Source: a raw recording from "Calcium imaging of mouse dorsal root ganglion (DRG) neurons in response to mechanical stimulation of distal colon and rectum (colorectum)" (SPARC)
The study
Colorectum, spinal nerves and T12 to S1 ganglia are kept connected ex vivo in 32–34°C Krebs solution. The authors stimulate the colorectum mechanically and chemically while imaging whole ganglia, to find and characterize colorectal sensory neurons.

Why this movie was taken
It is one of many recordings across ganglia, mice and stimuli, not chosen for its content. It shows the L6 ganglion of one male mouse (20.7 weeks, zymosan group; treatment not described). VGLUT2 sensory neurons express GCaMP6f (VGLUT2-Cre x Ai95D), brighter when calcium rises. The stimulus, read from the file name, is probably graded distension (15 to 60 mmHg); onset times are not recorded. Few of a ganglion's neurons serve the colon. Widefield; 175 frames, one in 12 of 2100, over about 35 s (timed from this mouse's other recordings), so brief events can be missed. Scale unknown. Top: fluorescence as deposited, reduced in size. Bottom: same field, aligned, each spot's rise over baseline relative to its surroundings (black none, white 4%), lightly smoothed; it hides field-wide changes, and movement, focus shifts or debris can light it up. Rings or crescents there are probably dust.

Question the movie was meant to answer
Do any neurons in this ganglion change calcium during the recording, and if so where and when?

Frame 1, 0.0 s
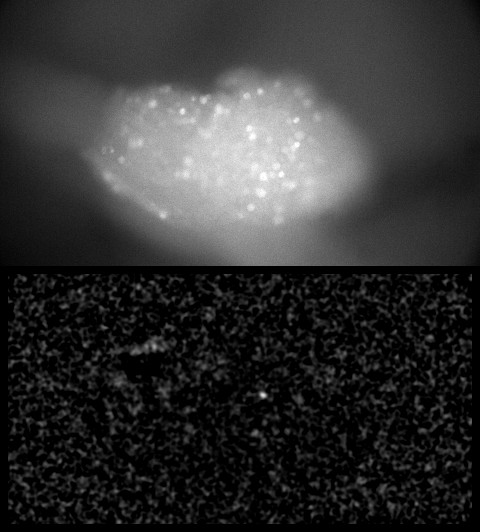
The L6 dorsal root ganglion houses the cell bodies of sensory neurons, each with an axon that splits toward the periphery and the spinal cord. A few of these neurons should supply the colorectum through the pelvic nerve. Distending the gut wall opens mechanosensitive channels in their endings; spikes travel toward the cord and also invade the soma, where voltage-gated channels admit calcium and GCaMP6f brightens. The experiment asks which somata respond, probably to graded distension.

At this moment most of the ganglion looks quiet. Dozens of VGLUT2 somata stand out against the haze of out-of-focus neurons, but brightness alone does not mean firing: it may reflect more GCaMP6f, higher resting calcium or shallower position. Only one compact, soma-sized spot is clearly above its own baseline, near the middle of the ganglion beside a pair of bright somata. It probably marks a neuron whose calcium is already raised, either from ongoing firing or from a stimulus begun earlier, though one frame cannot exclude drifting debris. The elongated signal along the ganglion's margin, with a dark patch beside it, fits something out of focus lying over the tissue better than neurons firing together. Whether the central spot decays or recurs will test whether it is a calcium transient.

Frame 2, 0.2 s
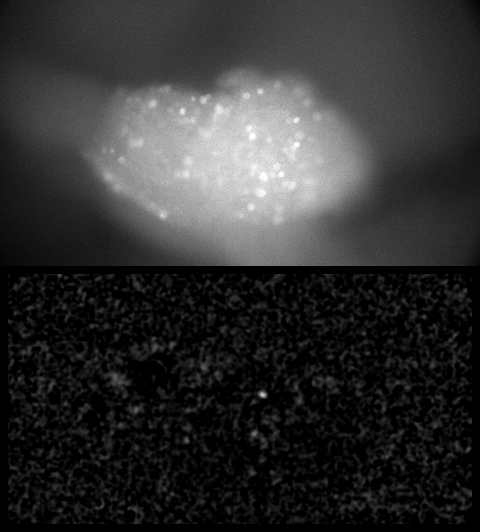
No neuron clearly starts a new calcium response in this interval. The central spot stays where it was, only slightly weaker, so it is not a one-frame flash. A soma could hold calcium raised this long, because GCaMP6f signals in sensory somata usually take hundreds of milliseconds to fall. The spot lies next to the bright pair without an obvious bright soma of its own, so it may be a dim neuron that was already active, or a stationary speck; 0.2 s cannot separate these.

The strip along the ganglion's margin has almost vanished, and its dark partner has moved a little inward. The ganglion itself has not moved, so a blurred particle drifting over the tissue is likelier than either a tissue shift or a row of neurons clearing calcium together. A fainter spot over a soma deeper in the central cluster was already hinted at before and remains too close to background to count as firing.

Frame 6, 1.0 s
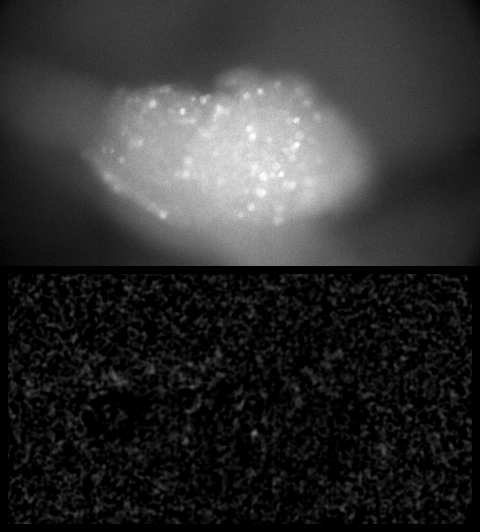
The candidate neuron beside the bright pair is probably clearing calcium. Its signal fades in place, step by step, from clear at 0.2 s to barely visible by 0.8 s and lost in the background at 1.0 s. This supports a decaying transient over a fixed speck. In sensory somata, a fall over several hundred milliseconds fits a brief burst, as pumps and mitochondria remove calcium and GCaMP6f releases it. The rise came before the recording or at its very start, so the trigger is unknown, and debris slipping out of focus is not excluded. No renewed rise appears, so there is no sign of continued firing.

The soma deeper in the central cluster keeps its faint excess while its neighbour fades. That makes chance flicker less likely, but a slightly raised resting level or a small focus difference would look the same. Elsewhere, a dark patch and faint arcs shift across the other half of the ganglion, more like drift or dust than neurons losing calcium.

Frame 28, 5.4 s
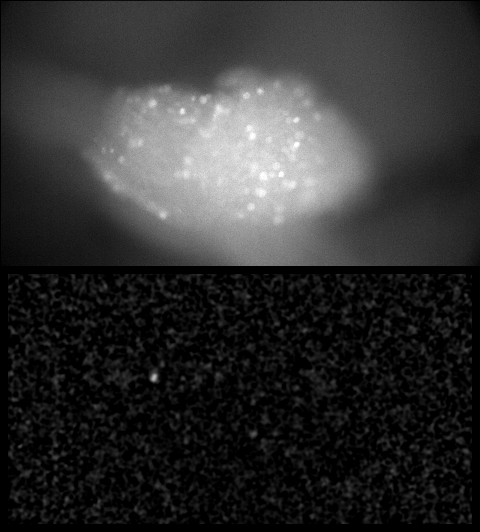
One sensory neuron has probably just fired. A compact, soma-sized signal appears close beside a bright soma near the ganglion's upper edge, at background until 5.0 s, up within one frame at 5.2 s and the strongest in the field at 5.4 s. So fast a rise fits a short burst of spikes invading the soma and admitting calcium through voltage-gated channels faster than pumps remove it. The cell is not obviously bright at rest, so it may hold little GCaMP6f or little resting calcium.

At the same moment, 5.0 to 5.2 s, the ganglion slides slightly and stays displaced, after lying still from the start. The loaded gut pulling on its nerve could do this, so a distension step may have begun. Neighbours with as much contrast stay dark, so the shift alone is unlikely to make the spot, though a passing speck remains possible until a decay is seen. A single coincidence cannot say whether this is a colonic afferent or a spontaneously active neuron.

The earlier candidate beside the bright pair has not recurred, so it did not fire strongly again. The soma deeper in the central cluster keeps its faint, fluctuating excess without a distinct rise. The dark patch and arcs faded by about 2.4 s, supporting drift.

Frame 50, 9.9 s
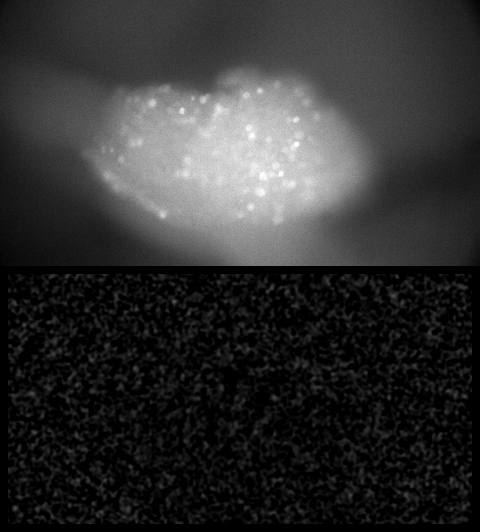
Sensory neurons at three sites are active while the ganglion is held displaced, from about 5.2 to 9.7 s. The compact cell near the upper edge fires twice: its first rise decays to near baseline by 6.0 s, then a second burst peaks at 6.4 s in exactly the same place and falls over about half a second. Two fast rises with slower, ordered falls support brief firing followed by calcium removal, and weaken the passing-speck reading.

From about 5.6 s two broader signals build in the other half of the ganglion, one over dim somata near its upper edge, the other in the hazy flank. Their soft outlines suggest deeper, out-of-focus neurons. The flank cell holds until about 7.6 s and is nearly gone by 8.4 s, although the tissue stays displaced. The upper one lasts, fluctuating, until the ganglion returns at 9.7 to 9.9 s, then fades over about half a second. It begins about 0.4 s after the shift and outlasts it, as calcium in a distension-driven neuron would; an effect of position alone should switch at once. The link to gut pressure is still inferred.

A faint, elongated patch at the opposite margin around 7.6 to 8.4 s is more likely tissue edge movement. By 9.9 s no soma stands out clearly; the central-cluster one has sunk to about half its early excess.

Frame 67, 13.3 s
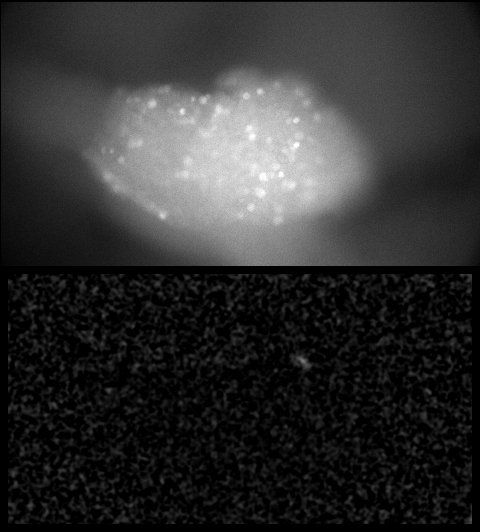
The neuron under the dim somata near the upper edge is probably firing again after a lull, in step with a second movement of the ganglion. From 10.3 to 11.7 s, with the tissue back near its starting place, no soma rises clearly above its baseline. The ganglion then slides again at 11.5 to 11.7 s, somewhat farther than before. The signal follows at 12.1 s, is clear by 12.3 s and reaches a plateau near 12.9 s that is still up, with a brighter core, at 13.3 s. This climb over about a second suggests several spikes adding calcium faster than the soma removes it.

The site is the one active from about 5.8 to 9.7 s, so this is a repeat response. A second, higher distension step tugging on the nerve would explain both the shift and the firing. The shape changes from rounded to elongated, perhaps because a neighbouring soma joins in or because the displaced tissue distorts it.

Movement alone is less likely: the rise lags the shift by about half a second, it is no larger than the first although the ganglion moved farther, and brighter somata nearby stay dark. The flank cell has not recurred, so it does not seem to share this drive.

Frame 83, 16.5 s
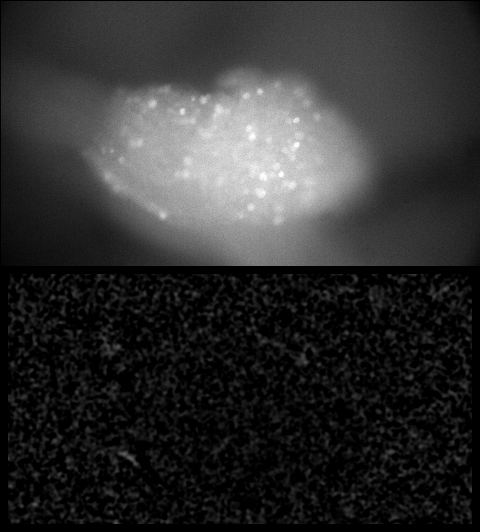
The neuron under the dim somata keeps its calcium raised for as long as the ganglion stays displaced, with a slow sag. Its signal fluctuates around a plateau to 14.9 s and declines gently through 16.1 s, which suggests continued firing that partly adapts. At 16.3 s the tissue begins to slide back, and by 16.5 s the signal is only a faint, irregular smear. A slowly adapting stretch-sensitive afferent would hold its firing like this during a maintained distension, although the pressure itself is not recorded.

The compact cell in the opposite half, beside the bright soma near the upper edge, fires once more. Its signal rises at 14.1 to 14.3 s and falls in order through 14.5, 14.7 and 14.9 s. It sits exactly where the signals of 5.2 and 6.4 s did and decays about as fast, so one neuron bursting repeatedly is now much likelier than a passing speck. The ganglion makes no step at this moment, so this burst is not tied to the onset or end of the presumed distension.

At 16.5 s a thin streak lies along the ganglion's lower margin and a diffuse patch at its upper margin. Both fit the tissue sliding back rather than firing.

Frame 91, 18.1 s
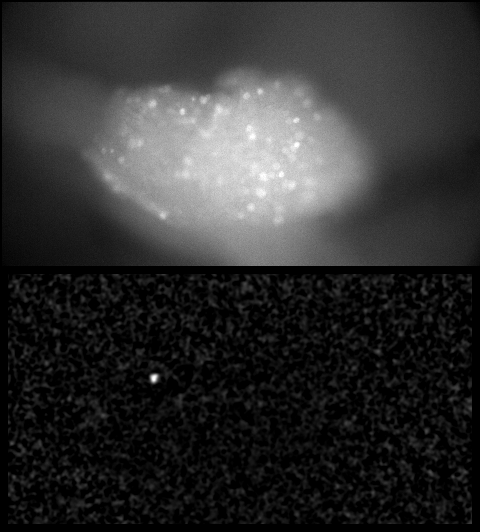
The compact sensory neuron is firing again, and calcium is building up in its soma. From 17.1 to 17.5 s the ganglion is quiet, then the compact, soma-sized signal begins at 17.7 to 17.9 s just beside a bright soma near the upper edge, and is stronger in the same place at 18.1 s. This climb within about 0.4 s fits a short burst of spikes, with calcium entering faster than pumps remove it. The site is the one that fired at 5.2, 6.4 and 14.3 s, to within a small fraction of a soma, so this is almost certainly a repeat by the same cell. Its neighbours do not change.

The ganglion slides a third time at 18.1 s, farther than before, perhaps as the next distension step begins. The compact cell was already rising before that, so the step probably did not trigger it.

The dim somata in the other half lose the last of their signal by about 17.3 s, shortly after the tissue returned, so their calcium has probably cleared. The lower-margin streak fades by 17.1 s and only faintly returns, consistent with tissue shifting.

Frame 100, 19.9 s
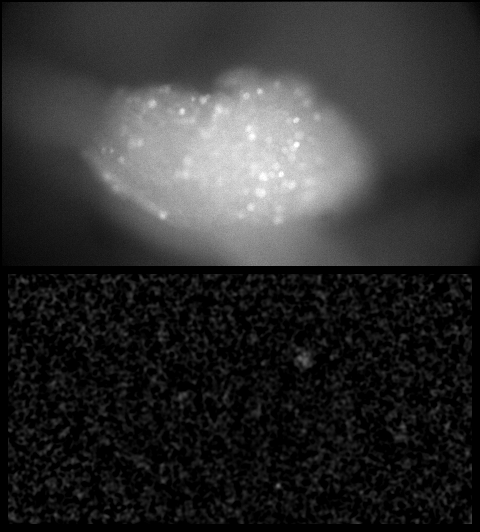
The neuron under the dim somata near the upper edge of the ganglion's other half gains calcium for a third time. Its signal appears at 18.3 s, is clear by 18.5 s and is broadest at 19.5 to 19.9 s. The ganglion slid at 18.1 s and remains displaced, farther than in the two earlier episodes, so the rise again follows a shift by a few tenths of a second. Rises near 5.8, 12.1 and 18.3 s thus each accompany a new, larger displacement. A staircase of distension steps would do this, and this group's published protocol used 5 s steps of rising pressure [PMC6513768], so a colonic afferent is the likely identity, though pressure is not recorded here. The signal does not grow with the displacement, which argues against a simple position effect.

The compact cell fires a double burst. Its signal peaks at 18.3 s, sags to a trough by 18.9 s, peaks again at 19.1 to 19.3 s and falls in order to near background by 19.9 s. The place and the decay over about half a second match its earlier bursts, so a speck moving through focus is unlikely. A tiny spot over a soma at the lower margin grew together with the displacement and probably reflects movement.

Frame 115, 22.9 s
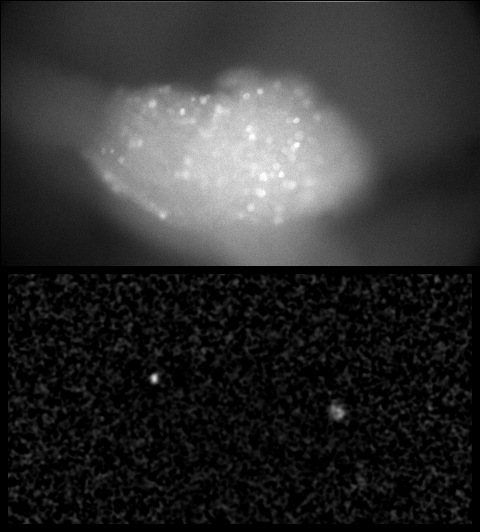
A sensory neuron deep in the ganglion's hazy flank is firing in a sustained way. Its signal rises from about 20.1 s, is clear at 20.5 s, strengthens to about 21.3 s and is still up in the same place at 22.9 s. A plateau of over 2 s suggests that continued spikes keep admitting calcium about as fast as pumps remove it. The site matches the flank cell of 5.8 to 7.8 s, so this is a longer repeat, and its soft outline fits an out-of-focus soma. It starts some 2 s after the ganglion's third shift, whereas its first bout followed a shift within about 0.6 s, so it does not keep a fixed delay to the presumed distension.

The neuron under the dim somata near the upper edge sags gradually but keeps its calcium raised through 22.3 s. It falls at 22.5 to 22.9 s, just as the ganglion slides back. A held stretch that ends then would explain both. The flank cell does not change as the tissue moves, so the shift does not account for its signal.

At 22.9 s the compact cell beside the bright soma near the opposite upper edge lights again in its usual place, probably a fresh burst.

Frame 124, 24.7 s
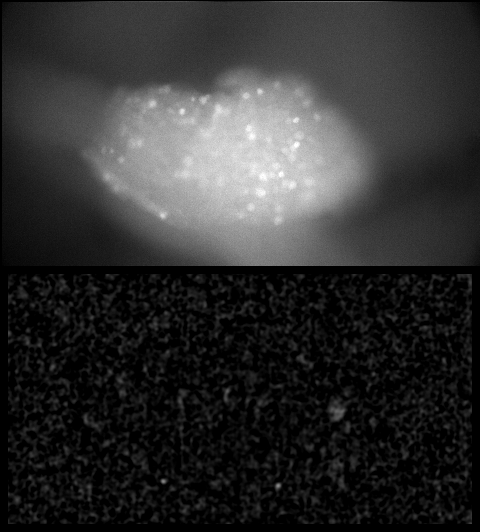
The compact neuron beside the bright soma near the upper edge completes a brief calcium transient. Its signal peaks at 23.1 to 23.3 s, then falls in place through 23.5 and 23.7 s and is nearly lost by 24.1 s. This ordered rise and fall fits a short burst of spikes, after which calcium is pumped out and GCaMP6f releases it. The site is that of all the earlier brief signals, so one cell is bursting repeatedly.

The neuron in the hazy flank keeps its calcium raised, weakening from about 24.3 s. Over 4 s of elevation, while the ganglion slid back and the compact cell rose and cleared, supports sustained firing; the dimming may mean slower firing. The neuron under the dim somata lost the last of its signal by about 23.7 s, after the tissue returned, so its third response is over.

At 24.5 s the ganglion slides for a fourth time, probably another distension step. At 24.7 s, tiny spots sit on two bright somata at the lower margin. Faint arcs and streaks appear with them at once, so tissue or focus shift is more likely than joint firing. A first hint of excess returns over the dim somata.

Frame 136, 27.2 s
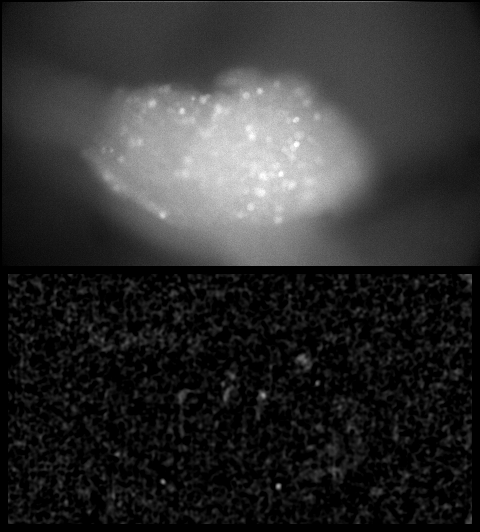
The neuron under the dim somata near the upper edge gains calcium for a fourth time: its signal is clear by 24.9 s, about 0.4 s after the ganglion's latest and largest shift, and is still up at 27.2 s while the tissue stays displaced. Four shifts have now each been followed by a rise here, so distension is the likeliest drive. The flank neuron, meanwhile, holds its calcium until about 26.1 s, fades through 26.4 and 26.8 s and is nearly lost by 27.2 s. Slowing or stopping spikes would let pumps clear it over about a second. Their opposite courses argue against one focus shift producing both.

The spot beside the central bright pair returns, climbing gradually to a plateau at about 25.7 s and persisting. That is slower than the two lower-margin somata, which jump with the shift within about 0.4 s and hold steady together, as a focus change would make them do. The delay favours calcium entering a soma, but the spot gains a tail as a dust-like arc beside it does, so movement past fixed dust still cannot be excluded. A compact spot just outside the ganglion at 25.1 to 25.5 s shows that debris can mimic a brief response.

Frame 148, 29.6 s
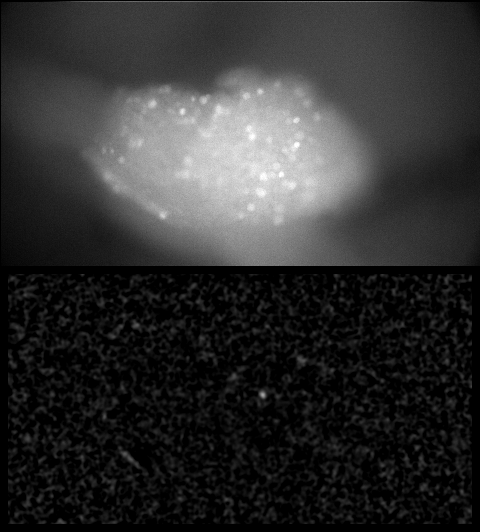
The neuron under the dim somata near the upper edge of the ganglion's other half keeps its calcium raised almost to the end of the fourth displacement. Its signal is strong at 27.6 s, dips near 28.4 s, recovers by 28.8 to 29.0 s, and is weaker but still present at 29.6 s. The dip and recovery suggest that spikes are still adding calcium, since clearance alone would only fall, though the tissue also jitters then. The ganglion slides back at 29.2 to 29.4 s, so the late weakening may mark the end of a stretch held for almost 5 s.

The candidate beside the central bright pair weakens at 28.4 to 29.0 s, returns at 29.2 s and is compact and strongest at 29.4 to 29.6 s, when the dust-like arcs have faded. It therefore does not simply follow those arcs, which makes a new calcium rise plausible again. However, the tissue shifts at the same moment: the two lower-margin somata and a broad haze in the flank lose their excess by 29.6 s, and a streak appears along the lower margin. Movement or refocusing could therefore also produce the spot, and firing there remains unproven.

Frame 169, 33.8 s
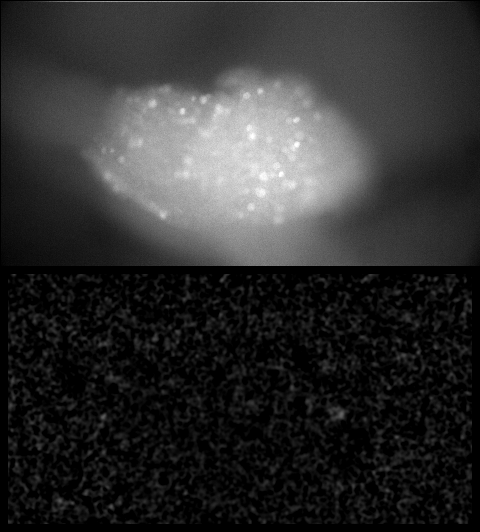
The compact neuron beside the bright soma near the upper edge fires one more brief burst: its signal appears at 31.0 to 31.2 s in its usual place, falls by about half at 31.4 to 31.6 s and is gone soon after. The ganglion is not stepping then, so this burst is not tied to the onset or end of the presumed distension. Later the neuron in the hazy flank starts to gain calcium again: a soft, roughly soma-sized signal, absent at 33.2 s, appears at 33.4 to 33.6 s and grows to 33.8 s at the site active from about 5.8 to 7.8 s and from 20.1 to 26.8 s. A third bout would fit recurring spikes in a deep, out-of-focus sensory neuron.

The candidate beside the central bright pair falls from 29.6 to about 30.4 s, lagging the tissue's return by half a second or more. That pace is close to calcium clearance in the compact cell, but the margin streak vanishes with it, so firing there stays unproven.

The neuron under the dim somata clears by about 30.4 s and shows no fifth rise, and the ganglion makes no fifth slide. A small spot beside tiny somata at the opposite end is present by 30.2 s, weakens after 31.8 s and returns, so it could be a weak response or a slight focus change.

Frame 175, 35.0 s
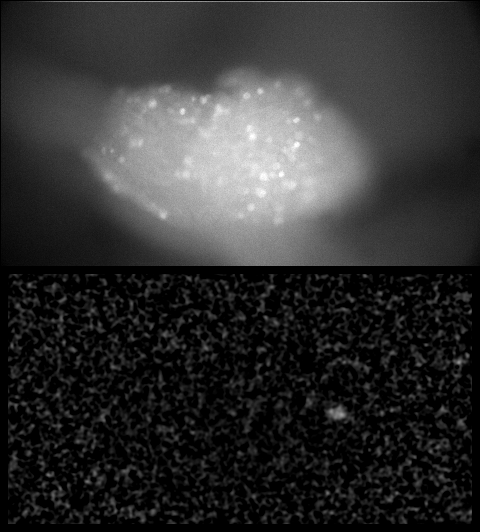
The neuron in the hazy flank is very probably in a third bout of firing. Its signal strengthens in place by 34.2 s and holds to the last frame, so continued spikes probably keep calcium entering about as fast as it is removed. A thin, dust-like arc beside it at 34.6 to 34.8 s suggests slight movement, but the signal precedes and outlasts it. The ganglion makes no new step before this bout, and the onsets near 5.6, 20.1 and 33.4 s keep no fixed delay to its four earlier shifts. The cell therefore seems driven by something other than pressure alone, such as gut contraction or intrinsic bursting.

The compact cell beside the bright soma near the upper edge fires again: its signal is barely hinted at 34.0 s, strong at 34.2 to 34.4 s, weaker at 34.6 s and close to baseline by 34.8 to 35.0 s. The place, the rise within one or two frames and the decay over about half a second match its earlier bursts, so a chance speck is unlikely. The dim somata of the other half stay quiet while no new shift occurs.

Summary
VGLUT2 sensory neurons in the L6 ganglion send axons to the periphery and spinal cord. Spikes that invade the soma admit calcium, which GCaMP6f reports until pumps and organelles clear it. Most somata showed no distinct rise in calcium.

The whole ganglion slid and was held displaced four times, mostly farther each time: about 5.0–9.8, 11.6–16.4, 18.1–22.8 and 24.5–29.3 s. This is probably the gut pulling on its nerve during four distension steps. A blurred neuron under dim somata near the upper edge rose a few tenths of a second after each shift, held its calcium raised, and cleared after the return. A second blurred neuron in the hazy flank was active at 5.6–8.2 s, 20.1 to about 27 s, and from 33.4 s to the end. In the opposite half, one compact cell beside a bright soma fired brief bursts, always in the same place, peaking near 5.2, 6.4, 14.3, 18.3, 19.2, 23.2, 31.2 and 34.3 s.

The spot beside the central bright pair decayed cleanly at 0–1.2 s in motionless tissue, but its return at about 25–30 s overlaps movement and stays ambiguous. The lower-margin spots mostly fit movement; the upper-margin strip at the start fits drifting debris.

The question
Yes. Calcium very probably changes in at least three neurons. The dim-somata neuron is the best candidate for a distension response: four rises follow four shifts (12.3–13.3, 19.7, 25.9–26.1 s). Another recording of this ganglion at a different focal plane shows a compact, stronger signal at the same site with the same four-step timing. The flank neuron (21–23, 35.0 s) and the compact cell (6.4, 18.3, 23.3, 34.3 s) are also well supported, but neither keeps time with the shifts. Pressure was not recorded, so the stimulus timing is inferred from tissue movement.

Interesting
1. The dim-somata neuron answers even the first, smallest shift, and in two recordings of this ganglion during mucosal flow the same site also stays raised through most of the stimulus. Afferents answering both flow and all four distension pressures have been classed as muscular-mucosal in L6 [PMC6513768]. Confidence is moderate for a colorectal afferent and low for the class, because flow may also stretch the gut. Synchronized pressure recording and retrograde labelling from the colon would test it.

2. The flank neuron holds its calcium raised for seconds, while the compact cell's signal halves within about half a second. Neither keeps the same timing in the companion distension recording. Ongoing discharge, gut contraction or input from another organ could explain this. Confidence is moderate that distension steps do not set their timing. Recording before any stimulus and after cutting the nerve would separate these.

3. Two somata at the lower margin brighten with each larger displacement and without delay, together with dust-like arcs. This fits movement or focus, whereas the dim-somata neuron lags the shift and does not grow in proportion to it. High-threshold afferents would also grow with pressure, so confidence is moderate. Imaging several depths at once, or a calcium-insensitive marker in the same cells, would settle it.

